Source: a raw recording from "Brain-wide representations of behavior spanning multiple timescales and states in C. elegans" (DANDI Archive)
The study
The authors image calcium in neurons across the head of freely crawling adult C. elegans while measuring locomotion and feeding, to ask how neurons represent behaviour, over which timescales, and how this depends on the animal's state.

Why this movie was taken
It is one baseline recording of 38 worms, with no stimulus; nobody chose it for what it shows. Young adult, NeuroPAL strain SWF702. Spots are neuronal nuclei: GCaMP brightens with calcium; red markers are calcium-insensitive. Left: GCaMP as recorded, turning with the stage-tracked head. Top right: GCaMP centred and rotated to hold the head roughly still. Bottom right: red markers, aligned alike; changes shared by both right panels are motion or focus. Neurons are not identified. Spinning-disk volumes about 0.6 s apart; 100 frames, 0 to 59.55 s, volumes 599-698 of 1600. Pixels 0.36 µm. Maximum projection over depth, so nuclei overlap; lightly smoothed, fixed contrast, no bleaching correction; fast movement smears nuclei. A separate camera scored reversals (backward crawling over 1 s) at 0.0-4.8, 14.4-20.5, 29.5-37.3, 46.9-49.9 and 57.1-59.6 s, and pharyngeal pumping.

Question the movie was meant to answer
Does GCaMP brightness in any head nuclei change over the minute, independently of the red markers, and is any change related in time to crawling direction or feeding?

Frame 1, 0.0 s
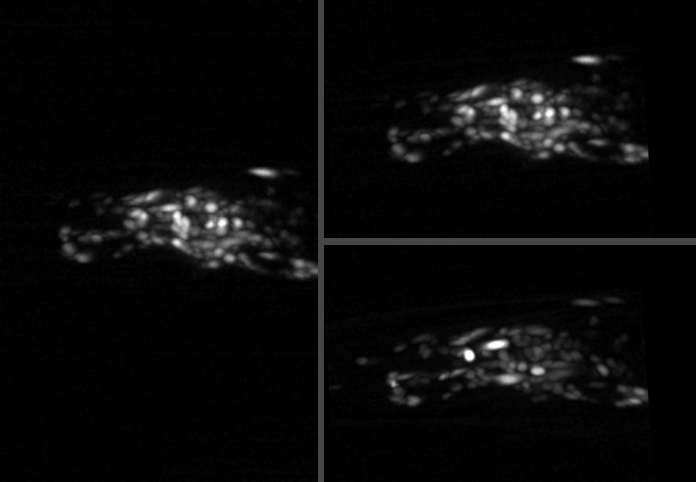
The worm's head holds most of its roughly 300 neurons, packed in ganglia around the pharynx and nerve ring, where sensory, inter- and motor neurons synapse. Many of these neurons signal with graded voltage. Depolarisation opens calcium channels, and the calcium reaches the nucleus, where GCaMP reports it with a lag of a second or so. From other work, interneurons such as AVA, AVE, AIB and RIM are active in backward crawling, while AVB and RIB favour forward crawling; pharyngeal motor neurons and serotonergic NSM are tied to feeding. The recording asks which neurons follow these behaviours as the undisturbed worm switches between them.

The worm is now reversing, by the separate camera's score, with its head gently curved. GCaMP is uneven across the dense central ganglia: a clump of nuclei and several round neighbours are bright, while many nuclei stay dim. An isolated elongated nucleus beyond the main mass is bright in GCaMP but weak in the red markers, whereas some of the strongest red nuclei are not especially bright in GCaMP. Brightness here therefore does not simply follow the markers, but one frame cannot separate high calcium from high GCaMP expression or overlapping nuclei. Reversal-active cells should dim once forward crawling resumes, after about 4.8 s.

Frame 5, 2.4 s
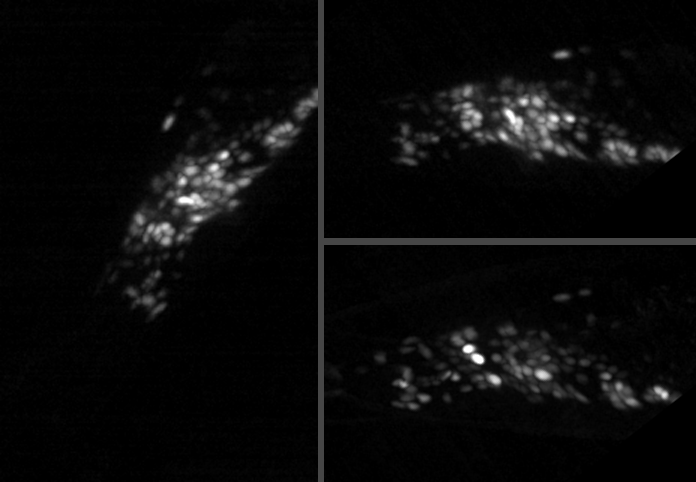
The worm is still reversing, and at least one neuron near the nerve ring gains calcium as it does so. A nucleus just in front of the presumed ring, on the ventral side of the two strongest red nuclei, brightens by about 40% in GCaMP from 0.6 to 2.4 s while the faint red signal there stays flat, as expected of a cell that is active during backward crawling. The neck muscles, driven by head motor neurons, meanwhile bend the head one way by 0.6 s and back through a large angle by 2.4 s. The row of ganglia straightens around 1.8 s and arches again, as expected if undulations run forward along the body during backward crawling. Nuclei farther back, probably the retrovesicular ganglion and ventral cord, have come into view; this is not activation, because the red markers appear there too.

The bright central clump stays bright, but it sits near the ceiling of the displayed range, so moderate changes would not show. The isolated nucleus dims in GCaMP while its red signal changes less, so its calcium is probably falling while the worm backs up.

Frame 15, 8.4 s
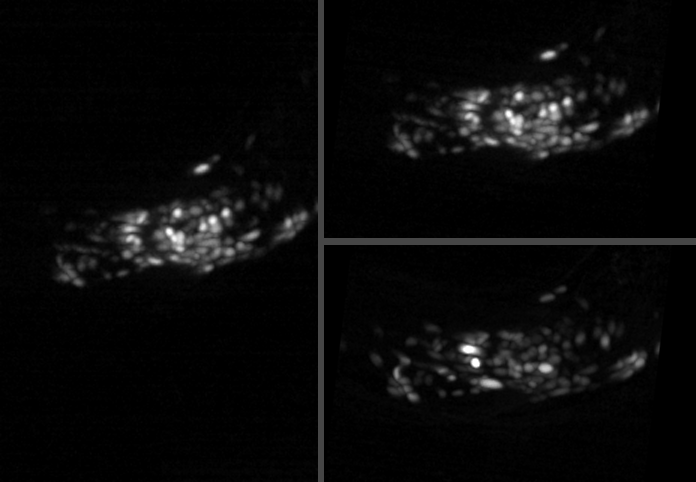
The worm switches from backward to forward crawling at about 4.8 s, and single neurons follow the switch although no broad group does. The nucleus ventral to the two strongest red nuclei goes on brightening to about 6 s, then loses some 40% of its GCaMP signal by 8.4 s with no steady change in the faint red there. That lag of a second or so is what slow nuclear calcium would give in a reversal-active cell, such as one of the AVA, AVE, AIB or RIM class, though it is not identified.

The isolated nucleus does the opposite. Its GCaMP-to-red ratio bottoms out at 4.8-5.4 s and is about 60% higher by 8.4 s, as expected if its calcium rises with forward crawling. The bright central clump persists, which fits high expression or steady calcium, though it is close to the display ceiling.

The neck stays curved across the switch, then between 7.2 and 8.4 s it swings and bends slightly the other way. If the rear nuclei are ventral cord, contraction probably shifted from ventral to dorsal muscle. Because the isolated nucleus was already recovering from 6 s, before that swing, bending alone does not explain its rise.

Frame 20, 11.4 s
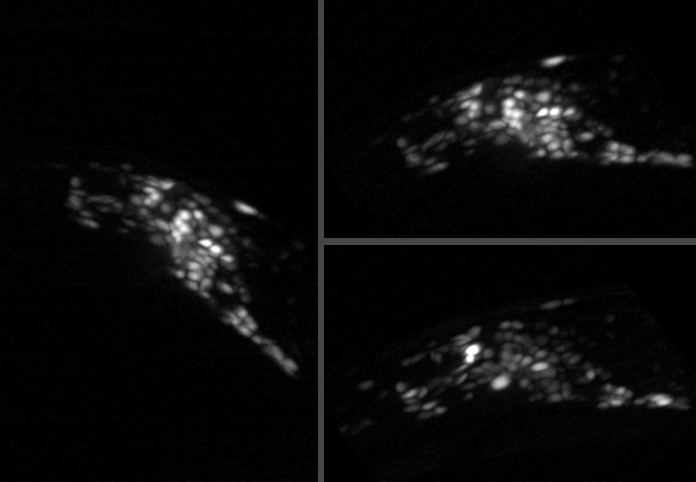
The worm is crawling forward, and two neurons now stand in opposite states. The isolated nucleus climbs until its GCaMP-to-red ratio is nearly double its value at the end of the reversal, while the nucleus ventral to the two strongest red nuclei falls to less than half its peak by 10.2 s. Both changes build over several seconds, through successive bends, so they follow the forward run better than single head swings. The isolated nucleus lies alone on the dorsal side. It could be RID, an unpaired dorsal neuron whose calcium rises in forward crawling and falls in reversals (PMC5120884), but position alone does not identify it. A nucleus on the ventral edge beside the presumed nerve ring, just in front of a strong red nucleus, is also modestly brighter than during the reversal.

The slight bend seen at 8.4 s straightens and by 11.4 s becomes a clear arch toward the side carrying the rear nuclei. If those are ventral cord, contraction has shifted from dorsal to ventral muscle. In other recordings SMD and RMD motor neurons alternate with such bends, but no pair of nuclei visibly trades brightness here, and crowding could hide it. More cord nuclei enter view in both channels.

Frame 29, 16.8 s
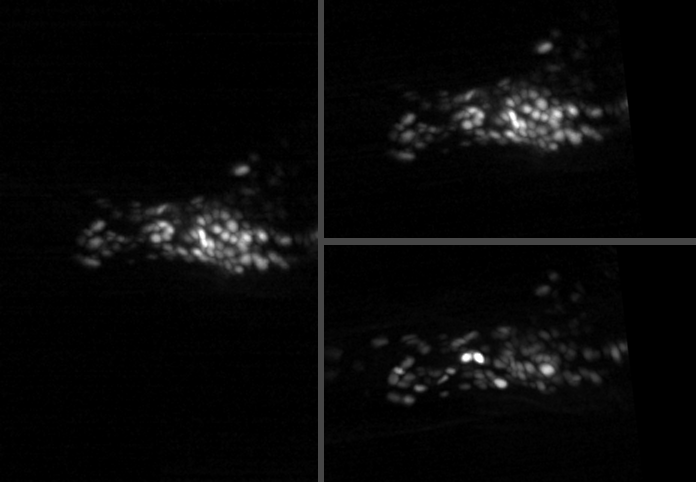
The worm goes from forward to backward crawling at 14.4 s, and the two direction-related neurons exchange states. The nucleus ventral to the two strongest red nuclei brightens by about three quarters between 14.4 and 16.8 s, with little red change, as it did in the earlier reversal. The isolated nucleus's GCaMP-to-red ratio, near its maximum at 13.2-13.8 s, is already falling at 14.4-15.0 s and has lost about a quarter or more by 16.8 s. Its raw brightness jumps between volumes, but its red signal jumps with it, so that flicker is mostly depth and the ratio's steady decline is the calcium change. This is the behaviour expected of a forward-active neuron such as RID (PMC5120884).

The nucleus on the ventral edge beside the presumed nerve ring also slips back from its modest forward-run brightness. The central clump stays bright across the change.

The neck's arch toward the presumed ventral cord begins to reverse by 15.6 s, and the head swings through a large angle by 16.8 s. Contraction has probably shifted to dorsal muscle. The isolated nucleus becomes rounder, probably as its side shortens.

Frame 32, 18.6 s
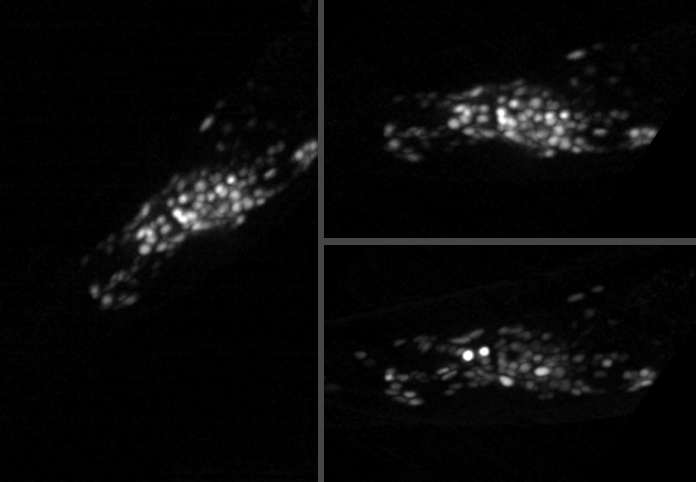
The worm continues to reverse, and the calcium states set by the reversal hold. The nucleus ventral to the two strongest red nuclei reaches a plateau, roughly twice its forward-crawling level, while the isolated nucleus has lost more than a third of its forward-run GCaMP-to-red ratio and stays low. Since the red signal of the isolated nucleus falls much less, the dimming is mainly calcium rather than shape or depth.

The neck muscles finish the large swing seen at 16.8 s: most of the turn is over by 17.4 s, after which the head moves little. The neck goes from nearly straight to slightly arched, with the isolated nucleus on the outer side. That nucleus lengthens again in both channels, as expected if its side is now being stretched.

With the head steadier, several round nuclei behind the bright clump stand out by 18.0 s without equally strong red signal, while the worm is still backing up, so they are not simply forward-active. The two strongest red nuclei merge and separate again, showing how bending reshuffles overlap. The clump stays bright, and the rear group, probably retrovesicular ganglion, enters view in both channels.

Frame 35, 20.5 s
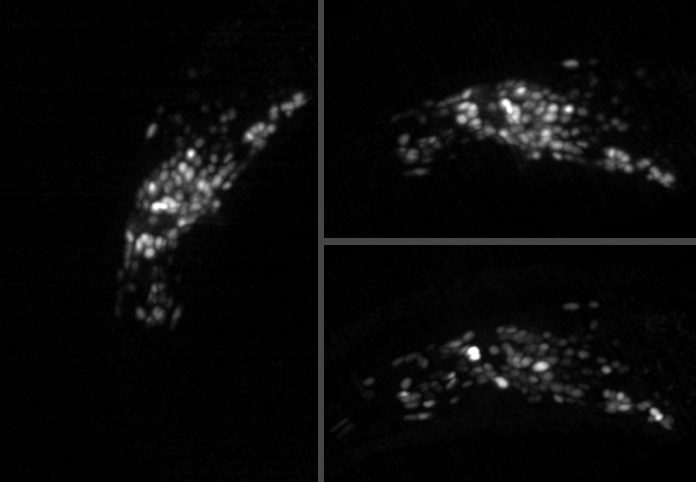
The worm reaches the scored end of its reversal with its direction-related neurons at opposite extremes. The isolated nucleus's GCaMP-to-red ratio is down to about half its peak in the forward run, although its red signal has not fallen in step, and the nucleus ventral to the two strongest red nuclei is about as bright as at the end of the first reversal.

The head and neck deepen their bend toward the side carrying the rear nuclei. Those nuclei now resolve into a compact group followed by a narrow string in both GCaMP and the red markers, strengthening their reading as retrovesicular ganglion and ventral cord. Ventral muscle is therefore probably shortening while dorsal muscle lengthens. From other work, reversals often end in a ventral turn driven by head neurons such as SMDV and RIV; this bend could be its start or just another undulation.

No abrupt GCaMP change accompanies the bend itself; both direction-related changes were under way before it deepened. The nucleus-poor gap ahead of the clump, probably the nerve ring, widens and narrows in both channels as tissue shifts, and the two strongest red nuclei merge again.

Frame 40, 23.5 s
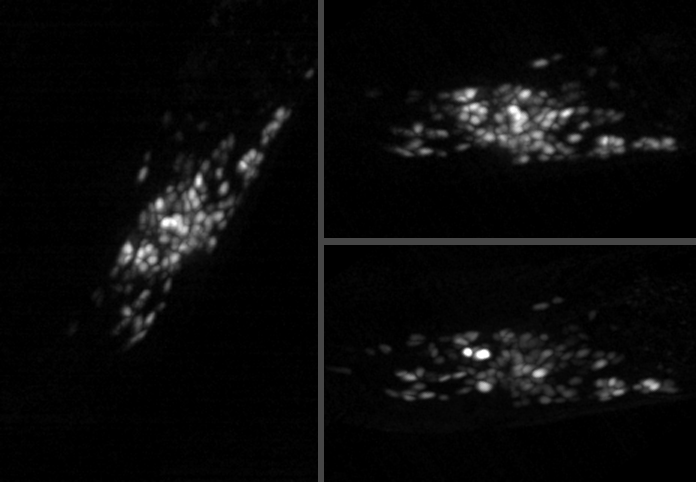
The worm has returned to forward crawling, but its neurons catch up only after a delay. The nucleus ventral to the two strongest red nuclei stays at its reversal level until about 22.9 s and is clearly dimmer by 23.5 s. The isolated nucleus sits at its minimum GCaMP-to-red ratio through about 22.3 s and then begins to recover, by a little over a tenth at 23.5 s. The same lag of one to three seconds followed the first reversal, so calcium in the nucleus, the sensor or the worm's slow pick-up of forward speed probably sets it.

The neck muscles relax the ventral-side bend seen at the end of the reversal. The arch persists through about 22.3 s, then opens quickly, leaving head and presumed ventral cord nearly in line by 23.5 s. Ventral muscle is probably lengthening as dorsal muscle takes over. The bend did not tighten into a sharp turn, so an ordinary undulation now looks likelier than the start of a ventral turn. As the neck straightens, the presumed nerve-ring gap closes and the nuclei ahead of it regroup in both channels, so this is tissue rearrangement rather than activation. The central clump stays bright.

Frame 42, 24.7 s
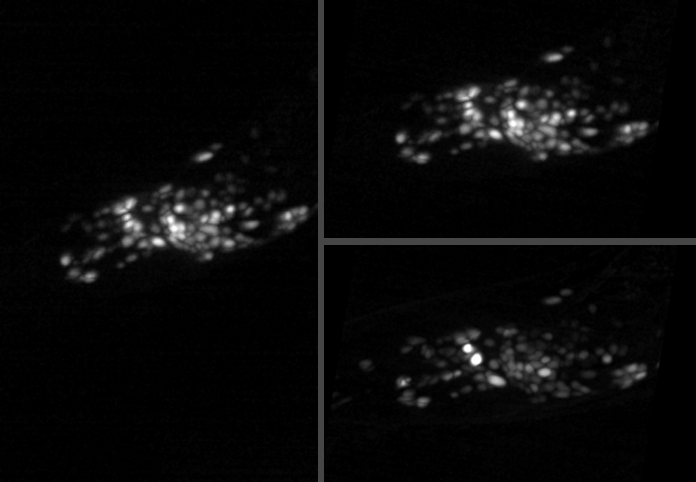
The worm continues crawling forward, and a third neuron becomes active. A nucleus on the ventral edge beside the presumed nerve-ring gap brightens in GCaMP at 24.1-24.7 s. It lies just in front of a strong red nucleus and partly overlaps it here, so that red signal is not its own and the size of the rise is uncertain. The isolated nucleus keeps recovering, its GCaMP-to-red ratio now a quarter or so above its minimum, while the nucleus ventral to the two strongest red nuclei keeps dimming. Both fit the forward run.

The neck muscles carry the undulation past straight into the opposite bend. The presumed retrovesicular ganglion and cord, in line with the head at 23.5 s, angle toward the isolated nucleus's side by 24.1 s, while the front of the head tips the other way. Dorsal muscle is probably shortening in the neck as ventral muscle begins to shorten nearer the nose, as expected if forward crawling sends bends from head toward tail. Nuclei near the nose smear in both channels at 24.1 s, so this swing is fast. The presumed gap reopens, and the central clump separates into individual nuclei as tissue shifts, which does not require their calcium to fall.

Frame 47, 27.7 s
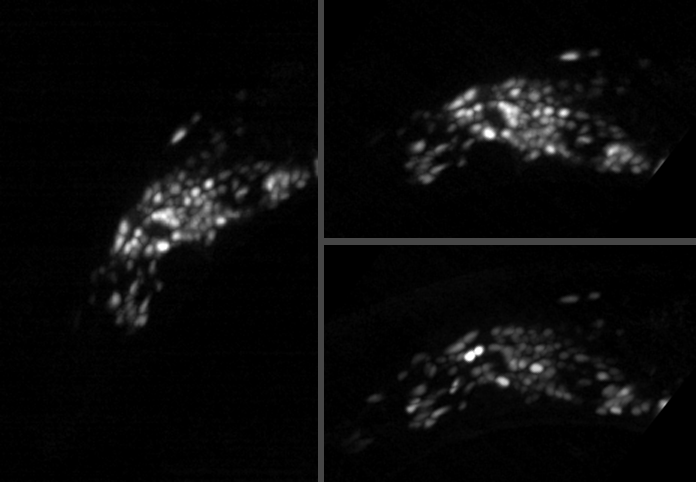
The worm is still crawling forward, and the nucleus on the ventral edge beside the presumed nerve ring becomes one of the brightest in GCaMP. From 25.3 s onward it is more than twice its level during the last reversal, while red at its own position, just in front of the strong red nucleus, changes little. This is a strong case for a calcium rise. Because it outlasts a brief straightening of the head, it does not follow each head swing.

The other direction-related neurons agree. The isolated nucleus's GCaMP-to-red ratio rises to about 1.6 times its minimum by 27.7 s, and the nucleus ventral to the two strongest red nuclei dims to about half its reversal level by 25.9-26.5 s. The central clump stays bright.

Head and neck muscles build a deep bend toward the presumed ventral side. The front of the head tips ventrally by 25.3 s, straightens partly by 25.9 s, then curls hard by 27.7 s. By then the neck, bent dorsally at 24.7 s, has joined one continuous ventral arch, so ventral contraction has probably spread backward from near the nose, as in a forward undulation. Nuclei smear in both channels at 26.5 s, so that volume's brightness is unreliable.

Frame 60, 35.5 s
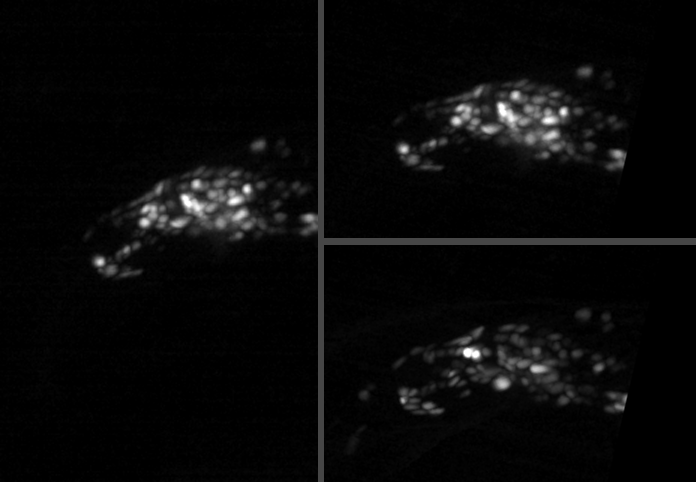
The worm goes from forward to backward crawling at 29.5 s, and several single neurons follow although no broad group does. The nucleus ventral to the two strongest red nuclei more than doubles in GCaMP by 34.9 s, its strongest rise so far, with red there flat. The isolated nucleus's GCaMP-to-red ratio falls steadily, from about 1.6 at 28.3 s to 0.9 at 35.5 s. The nucleus on the ventral edge beside the presumed nerve ring fades gradually rather than switching off, losing about a third of its signal by 35.5 s while red there changes little. These are the third rise and third fall, each on the expected side, for the first two cells.

From 34.3 s one of the foremost neurons, near the nose, brightens: by 35.5 s it is about three quarters brighter in GCaMP while red there rises only slightly. It did nothing comparable in the earlier reversals, so a sensory or bend-related response late in this one is possible.

The ventral arch flattens around 30.1-31.3 s and returns by 32.5 s without interrupting any of these trends, which weakens bending as their cause. The isolated nucleus rounds up at 35.5 s in both channels, as in the last reversal, probably because nearby dorsal tissue shortens.

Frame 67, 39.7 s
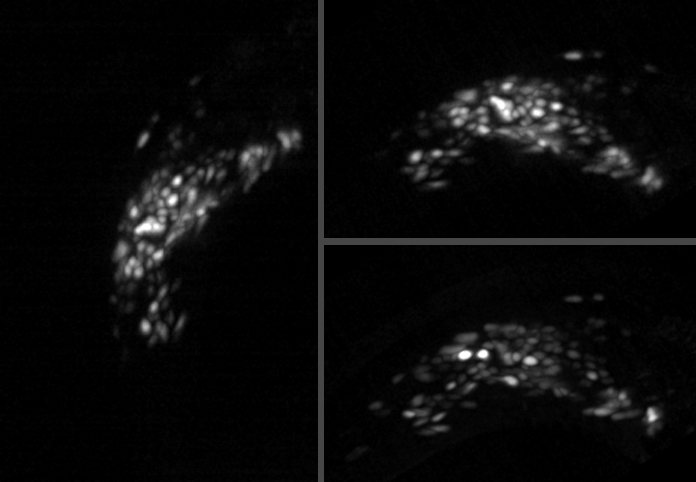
The worm ends its reversal at 37.3 s while one of its foremost neurons, near the nose, reaches a calcium peak. That nucleus is about twice its starting brightness in GCaMP at 36.7-37.9 s, with little red change, and begins to fade by 39.1-39.7 s. It began to rise about 3 s before the reversal ended, so the ventral bend that follows did not start it; a response to the nose's own movement, to contact or to the coming turn are all possible. The nucleus ventral to the two strongest red nuclei also peaks, at 36.7 s, and then declines. The isolated nucleus reaches its lowest GCaMP-to-red ratio at about 36-38 s and has begun to recover by 39.7 s. The nucleus on the ventral edge is down to roughly its resting level.

The worm goes straight into its deepest ventral bend so far after a reversal. The nose swings fast enough to smear in both channels at 38.5 s, and by 39.1-39.7 s head, neck and presumed ventral cord form one continuous arch. Ventral muscle is probably shortening along this length. From other work, SMDV and RIV drive ventral turns after reversals, so this may be such a turn, though a large undulation remains possible. Nuclei on the inner side crowd together.

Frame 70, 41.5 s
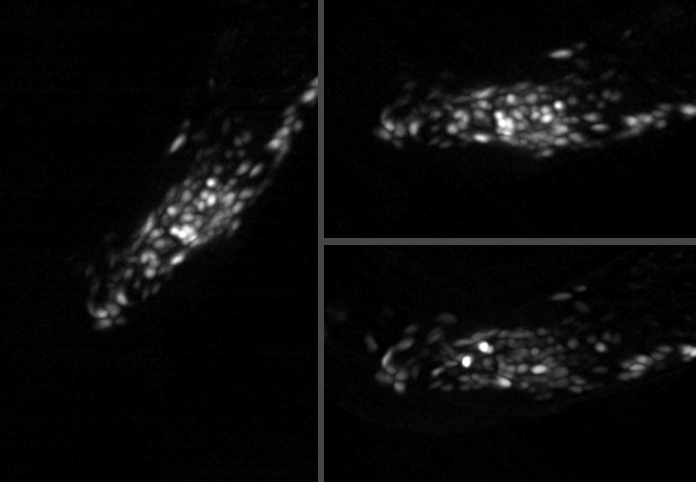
The worm is crawling forward, and neurons shift with it. The nucleus on the ventral edge beside the presumed nerve ring brightens in GCaMP again, to about twice its resting level at 40.9-41.5 s, without a matching rise in red. As before, it lies just in front of the strong red nucleus, so it is probably the same cell, and again it lights up some 3 to 4 s into a forward run. The isolated nucleus's GCaMP-to-red ratio is more than half again its minimum, and the nucleus ventral to the two strongest red nuclei is a third below its peak. The foremost nucleus that peaked at the end of the reversal has faded by 40.9 s.

Midway between the foremost group and the nerve ring, another nucleus is now about three times brighter in GCaMP than during the first 20 s, with red steady. It had brightened somewhat earlier, before this reversal, so its rise is not simply tied to this run.

Head and neck muscles release the deep ventral bend slowly at first, then quickly from 40.3 s. By 41.5 s the head is nearly straight and the presumed cord angles slightly dorsally, so dorsal muscle is probably taking over. Because the bend opened without tightening, a large undulation now looks likelier than a ventral turn.

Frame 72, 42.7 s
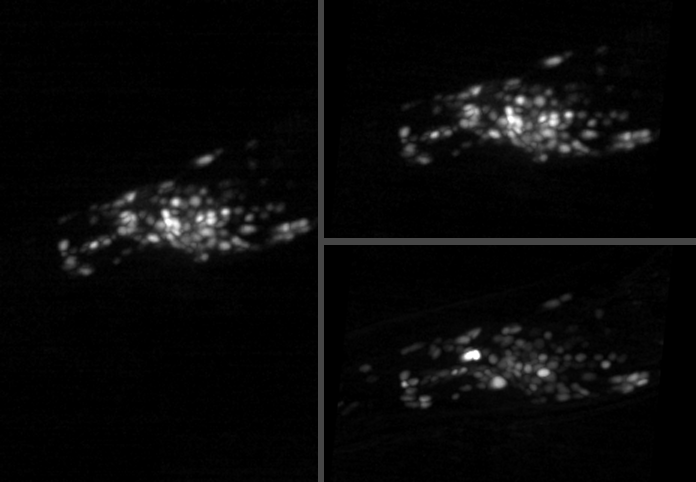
The worm keeps crawling forward, and the isolated nucleus continues to gain calcium: its GCaMP-to-red ratio is now nearly double its minimum in the reversal. The nucleus ventral to the two strongest red nuclei keeps falling, to little more than half its peak. The nucleus midway between the foremost group and the nerve ring stays bright.

The nucleus on the ventral edge beside the presumed nerve ring dims modestly as it and the strong red nucleus behind it draw together, until they nearly coincide. Overlap alone should not dim it, but a shift in depth could. This early fading, still within the forward run, suggests that its calcium does not simply mirror direction.

The neck muscles finish the dorsal half of the undulation before the head starts back ventrally. The head swings quickly toward the dorsal side between 41.5 and 42.1 s, then slows. By 42.7 s the nose region tips ventrally and the presumed cord, angled dorsally at first, falls back nearly in line with the head. Ventral muscle is probably taking over, beginning near the nose. The two strongest red nuclei also merge, so tissue is being rearranged nearby. The central clump stays bright.

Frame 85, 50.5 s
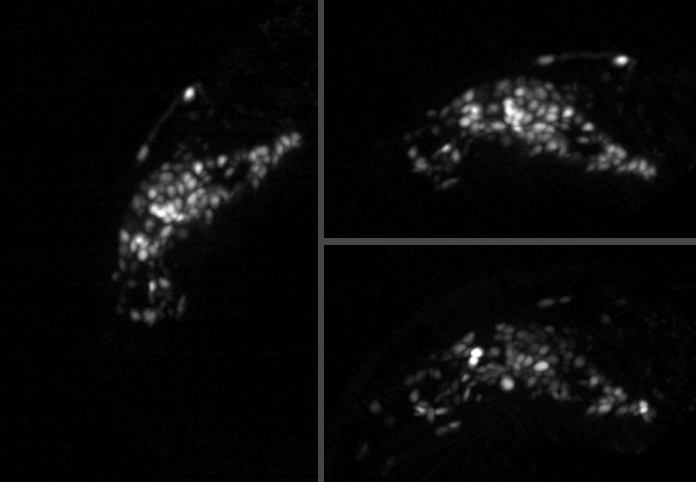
The worm crawls forward until 46.9 s, reverses until 49.9 s and resumes forward crawling, and its direction-related neurons follow for the fourth time. The isolated nucleus's GCaMP-to-red ratio peaks at about 44.5 s and falls by nearly a third by 49.9 s. The nucleus ventral to the two strongest red nuclei doubles between 43.3 and 49.9 s. Both begin to change at about 45 s, a second or two before the scored reversal, probably as the worm slows. The nucleus on the ventral edge, still above rest at 46.9 s, no longer stands out by 49.3 s.

At 48.7 s a very bright, red-poor spot appears about 22 µm behind the isolated nucleus, joined to it by a thin process. At 48.1 s that place was already in view and dark, so it did not enter from the edge of the field; the diffuse spot at 46.9 s lies farther back, about 34 µm, and is probably something else. Either its calcium rose abruptly or it moved into the imaged depth.

The head is nearly straight until 48.1 s, smeared in both channels. A ventral bend begins by 48.7-49.3 s and curls the nose by 50.5 s, probably as ventral muscle shortens, as at the ends of the two earlier long reversals. The central clump stays bright.

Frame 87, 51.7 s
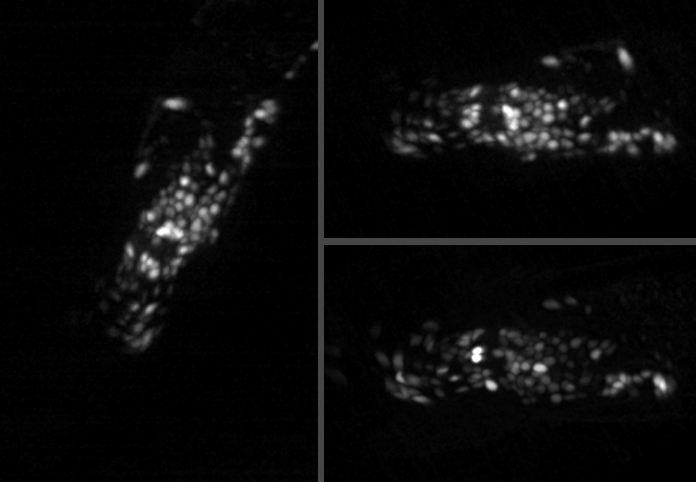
The worm is crawling forward, but its direction-related neurons have only begun to respond. The isolated nucleus's GCaMP-to-red ratio edges up by about a tenth, and the nucleus ventral to the two strongest red nuclei is slightly below its peak at 51.7 s. With the lag seen after earlier reversals, fuller changes would not yet be expected.

Head and neck muscles release the deep ventral bend, slowly until 51.1 s and then quickly. By 51.7 s the head and presumed ventral cord are nearly in line, while nuclei near the nose smear in both channels. Ventral muscle is probably lengthening as dorsal muscle takes over. As after the two earlier long reversals, the bend opens without tightening, so a large undulation is likelier than a ventral turn.

The bright spot behind the isolated nucleus persists in GCaMP 1.8 s after the reversal ended, stretched by 51.7 s. Its process bends sharply there and continues faintly toward the ganglia; with so little red, the spot may be a swelling of the process rather than a nucleus. The nucleus on the ventral edge beside the reopened nerve-ring gap has not clearly brightened. The central clump stays bright.

